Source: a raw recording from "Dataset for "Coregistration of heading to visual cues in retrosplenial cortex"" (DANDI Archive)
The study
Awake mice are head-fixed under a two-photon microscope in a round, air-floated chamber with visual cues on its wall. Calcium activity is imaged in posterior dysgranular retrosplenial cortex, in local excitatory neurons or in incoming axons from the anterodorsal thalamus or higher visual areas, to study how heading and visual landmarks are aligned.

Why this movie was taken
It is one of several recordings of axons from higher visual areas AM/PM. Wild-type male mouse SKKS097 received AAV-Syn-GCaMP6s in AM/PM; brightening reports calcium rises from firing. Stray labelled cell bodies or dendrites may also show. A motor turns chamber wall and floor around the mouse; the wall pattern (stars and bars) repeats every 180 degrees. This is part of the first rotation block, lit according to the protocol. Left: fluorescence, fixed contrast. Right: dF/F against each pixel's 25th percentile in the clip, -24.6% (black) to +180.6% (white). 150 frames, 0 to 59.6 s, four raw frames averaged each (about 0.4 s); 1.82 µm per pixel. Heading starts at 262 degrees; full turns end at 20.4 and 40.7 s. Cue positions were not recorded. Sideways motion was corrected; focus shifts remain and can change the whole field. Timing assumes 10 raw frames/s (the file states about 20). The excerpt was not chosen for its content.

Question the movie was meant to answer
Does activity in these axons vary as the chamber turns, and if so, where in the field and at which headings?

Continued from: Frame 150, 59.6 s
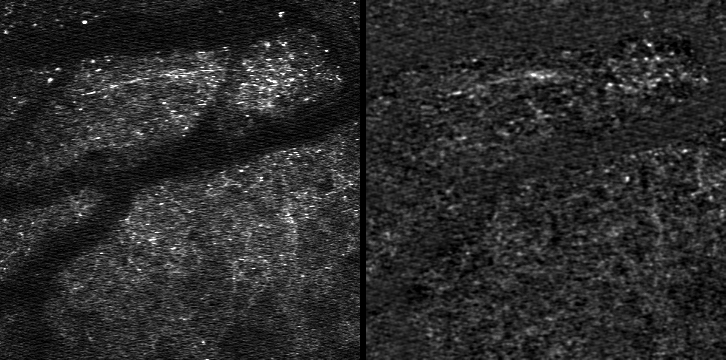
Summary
Axons from visual areas AM/PM run between blood vessels in retrosplenial cortex. Spikes open calcium channels along an axon and in its boutons, and GCaMP6s reports the calcium rise, decaying over a second or more. Activity was sparse and moved from group to group, and much of the order repeated every half turn. A long, curved neurite between the vessels was raised near 0, 10, 20, 30, 41, 50 and 59.6 s. A short oblique neurite beside the lower vessel was raised from 5.2, 25.6, 35.6, 46.4 and 56.0 s, and weakly near 17 s. Other events did not keep this rhythm: a row of boutons raised from 8 to 13 s, a long oblique neurite at 13.6 to 14.4 s, and several neurites from about 40 s, followed by a beaded group beyond the lower vessel that declined only by about 50 s. The tissue sat at a different depth from 21.2 to about 33 s and again at 38.4 to 39.6 s, with smaller shifts elsewhere, so changes at those moments cannot be read as shared input.

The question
Yes, in part of the population. The fine structure in the third turn best matches the first at the same phase of the 180-degree pattern, to within about 10 degrees (chance 45). The curved neurite prefers headings near 80 and 260 degrees; the oblique one begins near 0 and 180. Repeating structures lie on both sides of the lower vessel. Movement in depth is unlikely to be the main cause: the match survives when only steady frames are compared, the upper vessel band registers the large depth shifts but does not repeat every half turn, and neurites peak in sequence rather than retracing one back-and-forth motion. Another clip of this mouse and one of a second mouse with the repeating wall also repeat every half turn; two clips of a third mouse, whose wall is not listed as repeating, do not. This shows locking to the pattern's period. It does not show that vision is the cause.

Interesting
1. Twice-per-turn activity mirrors the symmetry of the wall. In rats, some retrosplenial neurons have directional tuning that matches the symmetry of their surroundings, and that pattern persisted in the dark (PMC9761682). These AM/PM axons might supply a similar ambiguity through vision, or follow eye movements or optic flow. I am fairly sure of the repeat and unsure of the cause. Rotation in darkness, a wall without symmetry, and eye tracking would test it.

2. Some bursts ignore the rhythm. The straight neurite of 41.2 s and the group beyond the lower vessel had no counterpart at other half turns, and the oblique neurite of 13.6 s never clearly returned. Arousal or locomotion might gate these inputs, though some may have left the plane. I am moderately sure of the difference. Pupil and running records over many turns would test it.

3. Calcium signals end at different rates. The straight neurite was almost lost by 45.6 s, while the group beyond the lower vessel lasted several seconds longer. Longer firing or slower clearance could explain this. Boutons are small enough for movement of a few microns to change their brightness (PMC7318612), so volumetric imaging with a calcium-independent marker and brief evoked bursts would be needed.

